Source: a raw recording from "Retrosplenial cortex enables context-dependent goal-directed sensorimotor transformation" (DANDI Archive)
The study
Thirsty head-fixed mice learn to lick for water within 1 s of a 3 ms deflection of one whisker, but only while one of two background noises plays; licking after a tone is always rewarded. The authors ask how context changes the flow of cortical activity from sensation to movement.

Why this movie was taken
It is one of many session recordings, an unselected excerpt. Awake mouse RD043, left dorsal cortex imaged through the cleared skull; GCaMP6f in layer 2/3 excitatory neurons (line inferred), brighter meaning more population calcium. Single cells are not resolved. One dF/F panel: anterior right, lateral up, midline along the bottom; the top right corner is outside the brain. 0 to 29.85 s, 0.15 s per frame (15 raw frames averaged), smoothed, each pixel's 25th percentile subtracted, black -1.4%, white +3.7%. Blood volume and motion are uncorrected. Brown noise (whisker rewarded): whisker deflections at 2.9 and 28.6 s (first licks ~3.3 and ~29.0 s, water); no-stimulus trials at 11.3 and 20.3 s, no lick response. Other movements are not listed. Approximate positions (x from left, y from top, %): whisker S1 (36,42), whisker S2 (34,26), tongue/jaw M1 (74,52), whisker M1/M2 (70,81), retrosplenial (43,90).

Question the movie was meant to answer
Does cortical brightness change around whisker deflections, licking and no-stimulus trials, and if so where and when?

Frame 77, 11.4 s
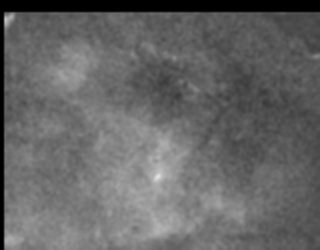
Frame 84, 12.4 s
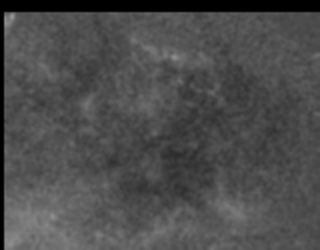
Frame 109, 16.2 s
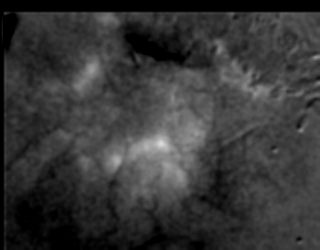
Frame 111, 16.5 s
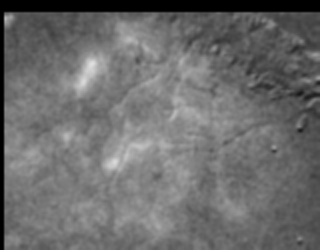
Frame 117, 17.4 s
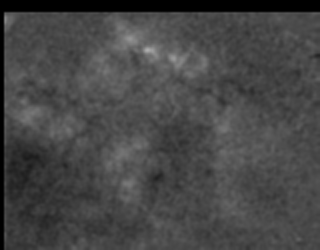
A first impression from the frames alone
One tiny point on an artery kink flips between bright and dark, and is also one of the late licking 'hot spots'. Seen: a sharp point is bright at about 10.5-11.8 s and again at 14.4 s. At 12.8 s it joins a thin bright curved line. The same point is dark at 16.5-17.9 and 21.1 s, then bright within the hot patch at 29.6-29.9 s. It lies at, or very near, the kink of the artery branch that darkened at 5.1-5.6 s. Established: GCaMP fluorescence is absorbed by haemoglobin, so a narrowed vessel looks relatively bright and a dilated one dark, and arteries show slow spontaneous vasomotion. Inference: the point is probably an arterial bend or diving arteriole whose calibre toggles over seconds without a stimulus. This revises note 9, which leaned toward focal neuronal activity. It also means part of the focal 'neuronal' peak at 29.6 s (note 18) may be vascular or displacement contrast on top of a real broad patch. A vessel this small could give a readout of local arterial tone within the calcium movie.

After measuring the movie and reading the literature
Tiny artery spot flickers in brain calcium movie
In two recordings of one mouse, a spot about 0.2 mm wide on the bend of a brain surface vessel swings brighter and darker, and darkened 1 to 3 seconds after all four movement bouts that could be followed, which fits a blood-vessel signal better than nerve-cell activity, although no blood measurement was made.

What could not be tested comes first: there is no reflectance, isosbestic, diameter or raw mean image, so blood is an inference throughout.

The first reader saw one sharp point that turns bright and dark on the bend of a cortical artery branch. The point is real. At (157,176) the centre minus surround swings from -1.15 to +1.1% dF/F, three times the spread of typical interior positions. The 21.1 s dark phase is weak and off-centre. It sits on the kink of the branch that darkens after the first lick.

The same site is the strongest quiet-period point in the other recording of this mouse, (158,178), again on the kink. It darkened 1.2-3 s after 4 of 4 movement onsets over the two recordings, each time in the lowest 0.8% of 360 grid positions, alongside the dark tree.

Blood is the best reading because of the vessel position, the shared darkening with the tree, the lick patch being bright in RD043b while the point is dark, and compact points with similar swings in a GFP mouse. The GFP support is limited: only 1 of 6 of those points lies on a strongly dark site (22 of 36 over all movies), and two of five tested GFP points brighten after movement.

Several tests went against my first account. Slow rise and fast fall, unlike calcium, appears in 1 of 5 events, so I drop it. Independence from the vessel holds in this clip (correlation 0.75 at 4 px, about 0 to 0.3 at 8-12 px) but not in RD043b, where the vessel brightens as a line. Whole-field displacement does not explain the quiet bright phase; flexing of the bend, or a dural vessel, remains possible.

Processing: averaging 15 frames, smoothing and session-wide F0 cannot place a fixed point on the same kink in two recordings. Subtracting the clip's 25th percentile does set an arbitrary zero, so the 'flip' is a swing about that baseline, and clipping hides the extremes.

At the late lick the point adds about 1 percentage point to a broad patch at 2.5-2.9%, so the patch is not merely the point.

The source paper's text does not mention vessels or haemodynamics. PMC12119086 already shows haemodynamic occlusion in GFP mice. What remains is a repeatable single-site example of a known confound in one mouse.

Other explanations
1. Mechanical: the bend flexes or shifts with pressure or movement (12%). For: sign changes around movement, displacement texture during licking. Against: bright phase with flat texture, one-signed difference image. Untested: sub-pixel registration, which needs raw frames.
2. Focal neuronal activity as main cause (5%). For: it is bright within the lick patch; bright events no longer separable by shape. Against: on the vessel kink in both recordings, follows the dark tree after movement, similar points in a GFP mouse. Falling below the 25th-percentile baseline is weak evidence alone, because that zero is arbitrary.
3. Skull, dural or window feature, or camera defect (3%). Against a camera defect: not the top point at that pixel in other mice. Against a speck: joins the dark tree. A dural vessel crossing there is untested.
4. Noise picked by eye. Rejected: 4.1 times the median fine-scale SD in quiet frames, and independently the top point in RD043b.

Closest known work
Nearest: PMC12119086 (opened). GFP signals in two-photon and widefield change with blood-vessel area, are comparable in size to activity sensors and spatially heterogeneous. Same mechanism; the passages read do not describe a single point on a vessel bend. What is left as new is only this example and its repeat in one mouse.
PMC7556878 (opened): awake mouse arteries dilate with locomotion and fluctuate spontaneously; two-photon diameter.
PMC8270975 (opened): vascular response onsets differ between compartments of one arbor; different scale and method.
PMC6971292 (opened): precapillary sphincters at penetrating arteriole branches; a few micrometres wide, so only a loose parallel.
PMC7481125 (abstract only): retrograde dilation of pial arteries in awake mice.

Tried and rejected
Asymmetric waveform as evidence against calcium: failed, 1 of 5 events, withdrawn. Focal independence from the vessel: 1 of 2 clips, narrowed. All fluctuating points on vessels: 22 of 36 overall, GFP 1 of 6, narrowed. GFP points all darkening after movement: no, two of five brighten. Movement texture as driver: correlation 0.08. Lagged coupling to surrounding brightness: about -0.3 at 1.2-1.5 s, -0.44 at the edge of the lag range; inconsistent, no claim. Tree co-fluctuation in quiet time: vessel pixels average r -0.06 and 0.03, against 0.76 at 3-6.5 s. Thin line at 12.8 s: not pursued. Movement sign in RD047 and RD055a: no epochs passed the threshold, not tested.

